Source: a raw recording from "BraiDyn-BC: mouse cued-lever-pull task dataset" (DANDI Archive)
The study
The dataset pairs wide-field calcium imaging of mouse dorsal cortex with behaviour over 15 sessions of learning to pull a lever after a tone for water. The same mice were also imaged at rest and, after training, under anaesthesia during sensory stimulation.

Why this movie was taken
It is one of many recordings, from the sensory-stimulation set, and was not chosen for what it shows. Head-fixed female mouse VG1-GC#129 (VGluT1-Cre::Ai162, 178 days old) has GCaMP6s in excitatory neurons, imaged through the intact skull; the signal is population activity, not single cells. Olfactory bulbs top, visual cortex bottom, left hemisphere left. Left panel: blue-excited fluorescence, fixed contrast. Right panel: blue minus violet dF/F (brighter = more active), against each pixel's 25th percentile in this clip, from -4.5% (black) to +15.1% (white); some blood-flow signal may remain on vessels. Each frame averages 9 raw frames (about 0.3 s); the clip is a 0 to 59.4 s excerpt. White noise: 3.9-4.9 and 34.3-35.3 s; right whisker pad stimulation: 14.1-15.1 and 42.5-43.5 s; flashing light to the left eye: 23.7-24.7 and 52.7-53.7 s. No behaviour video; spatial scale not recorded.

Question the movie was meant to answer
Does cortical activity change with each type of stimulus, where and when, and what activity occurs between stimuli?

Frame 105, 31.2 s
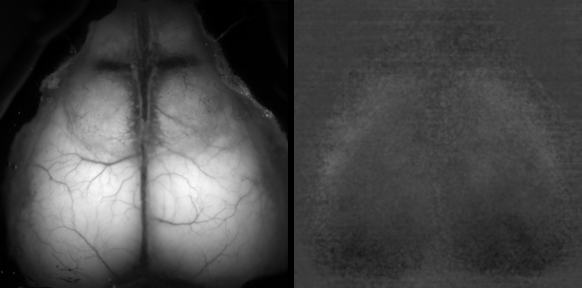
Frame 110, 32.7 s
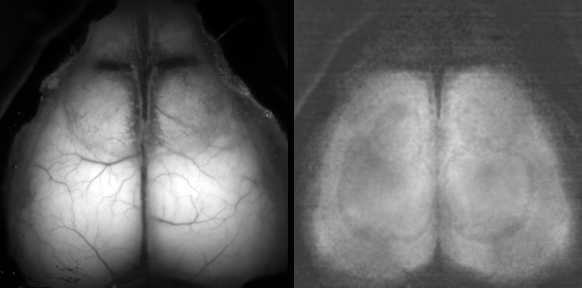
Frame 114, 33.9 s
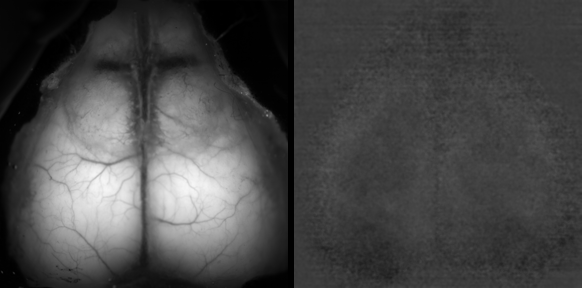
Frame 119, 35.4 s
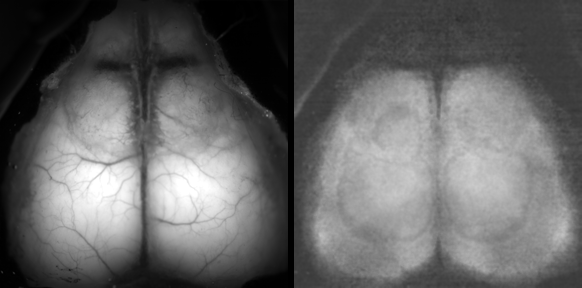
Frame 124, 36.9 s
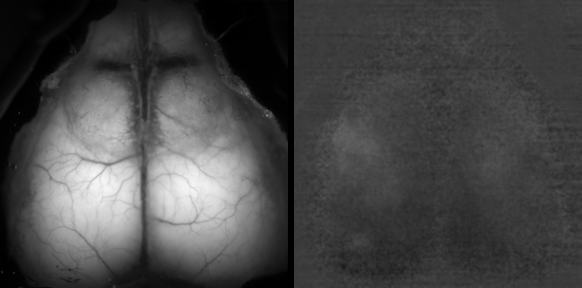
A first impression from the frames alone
The same small right visual strip is active about 2 s after the end of both left-eye flashes. Seen: at 55.5-55.8 s a sharply bounded strip stays active while nearly all other cortex is silent. At 27.0 s (frame 91), 2.3 s after the first flash ended, a compact bright focus of similar shape sits at the same place inside a wider active state. A weak patch remains there at 58.2 s. The notes treat the 55.5 s strip as a single event and do not match it to 27.0 s. Established: GCaMP6s decays over hundreds of milliseconds to about a second, so residual signal alone fits poorly with the strip's slow dimming while its neighbours collapse. Inference: a fixed, retinotopically restricted population may hold a local, stimulus-initiated Up state or a delayed thalamocortical reverberation that is decoupled from the global slow wave. Elongation along one axis could reflect the lamp position or the vertical-meridian border, where callosal axons concentrate.

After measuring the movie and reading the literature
Visual cortex stays active after light flashes stop
In one anaesthetised mouse, after both of two one-second flickers to the left eye, the same small patch of right visual cortex stood out most from its surroundings about 1.5 seconds after the light stopped, and then faded at about the ordinary speed of the calcium signal.

What decides the mechanism could not be tested here: whole-session trial averages, an atlas and electrical recording were unavailable. What follows rests on two flashes in one mouse.

After 2 of 2 left-eye flickers, the same small, front-to-back elongated patch of right visual cortex stood out most after the light had stopped: 3.1 dF/F points over its surround at 26.1 s and 3.6 at 55.2 s, 1.4-1.5 s after lights-off, against a usual spread of 0.5. A region drawn from one flash predicts the other, and no light-free window of the clip matches either. The signal is in the blue image with little violet change, and nothing moved. The first reader was right that 27.0 s and 55.5 s belong to one place.

The timing and meaning need correcting. Visual cortex responds during or just after the flicker, and the strip is already raised at 53.4 s. Its contrast then grows after lights-off. A deconvolution with an assumed decay places excess activity until about 26.1 s and 55.5 s. After that, contrast falls with a time constant of 1.0-1.3 s, like ordinary slow waves (1.15-1.46 s), so the focus at 27.0 s and the patch at 58.2 s are residue. Against my reading, the strip's own signal was falling from 54.3 s, only more slowly than its surround, so a locally slower decay is not excluded. Light-free foci of similar strength occur elsewhere in cortex. The left partner was as strong or stronger early after flash 1. The strip lies mid-hemisphere, not at a shown lateral border.

In two other anaesthetised mice, 3 of 3 flashes gave a right visual focus, but it was selective for light in only 1 of 2 mice and the narrow strip appeared in neither. Awake, the same mouse activates an overlapping patch without flashes, so it looks like a normal functional patch.

My account is a prolonged response to flicker, conspicuous at 55.5 s because the global wave happened to end; that isolated form was seen after 1 of 2 flashes. Whether retina, thalamus or cortex sustains it is untested.

The source paper reports the right VISp response and maps it over 2 s from onset; I found nothing on persistence in the passages read. The nearest result, Funayama 2015, is a late V1 phase lasting about 2 s after brief flashes in awake mice, not evident for flashes over 200 ms. Schwalm 2022 reports confined visual responses under medetomidine or light isoflurane and global ones in slow-wave state. This is a new case of a known kind.

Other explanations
1. Pure indicator residue of the response during the flash. Explains 27.0 s onward and 56-58 s. For 55.2 s it needs slower decay in the strip (1.90 s) than in its surround (1.29 s) or in that strip in most ordinary waves (0.77-1.45 s, baseline -4.7). For flash 1 the strip signal itself rises after lights-off (7.6 at 25.2 to 12.0 at 26.1 s) with its surround rising less. About 15% as the whole account.
2. Discrete delayed second response (rebound or after-discharge). For: weakening and return at 53.7-54.9 s, biphasic curve in VG1-GC#99. Against: global waves fall in between and dilute local contrast; VG1-GC#48 peaks ride on the ongoing rhythm. About 20%, overlapping the best explanation.
3. Local Up state decoupled from the global wave. For: strip active while the cortex mean falls to -0.8 at 55.8 s, 1 of 2 flashes. Against: after flash 1 it sits inside a global wave. No electrical recording; not separable from 2.
4. Prolonged retinal output after the red LED: not testable here; possible contributor, about 20%.
5. Spontaneous hot spot by chance: the patch can be active without flashes awake, but no light-free window of this clip matched. About 5%.
6. Blood flow, motion or processing artefact: see tried_and_rejected. Under 3%.
7. Callosal strip at the lateral V1 border: the position is mid-hemisphere; no atlas. Under 10%.

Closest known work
Nearest: PMC4537103, Funayama 2015 (opened): brief flashes evoke a biphasic mouse V1 response, the late phase starting hundreds of ms later and lasting about 2 s, in voltage, LFP, dye and calcium signals. Same: a late V1 phase. Differs: awake mice, oriented full-field flashes, no evident late LFP response for flashes above 200 ms. The 10 Hz flicker here is made of 50 ms pulses, so relevance is uncertain.
PMC12307678 (opened): same dataset and stimulus, right VISp response over 2 s; no persistence in the passages read.
PMC9722264, Schwalm 2022 (opened): wide-field calcium, contralateral-eye LED; confined visual response (6.9 mm2) in the persistent state (low isoflurane or medetomidine), 22.8 mm2 in slow-wave state. Same: confined v global recruitment. Differs: no post-offset persistence in the passages read.
PMC3504086 (opened): deep isoflurane adds a V1 component at about 130 ms, far earlier.
PMC7138610 (opened): RCaMP wide-field, fast rise then slower decay after visual stimuli.
PMC11906431 (opened): flash potentiation, no match in the passages found.
Left as new: only that the post-flicker excess is a compact repeatable patch, in two flashes of one mouse.

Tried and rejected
Not run, needs raw files: trial averaging over the whole recording, atlas overlay, retinotopy, electrophysiology. Processing checks: there is no depth projection. The 9-frame averaging blurs time by 0.3 s, too little to make an excess 1.4 s after light-off; the per-pixel 25th-percentile baseline is constant in time and cannot make a transient; violet subtraction did not create it, since it is in the blue panel. The 59.4 s excerpt is the real limit: two flashes. A violet contrast of 0.84 at 25.5 s had the same sign as the signal, so subtraction reduced it. Drift and duplicates: none. ROI circularity: cross-flash ROI still works. Unnormalised high-pass peaks were pulled to the cortex edge, replaced by mask-normalised filtering. Mirror control was not silent after flash 1. Separate late focus at 27.0 or 58.2 s: rejected as residue. Flash-exclusive tissue: rejected by the awake movie.

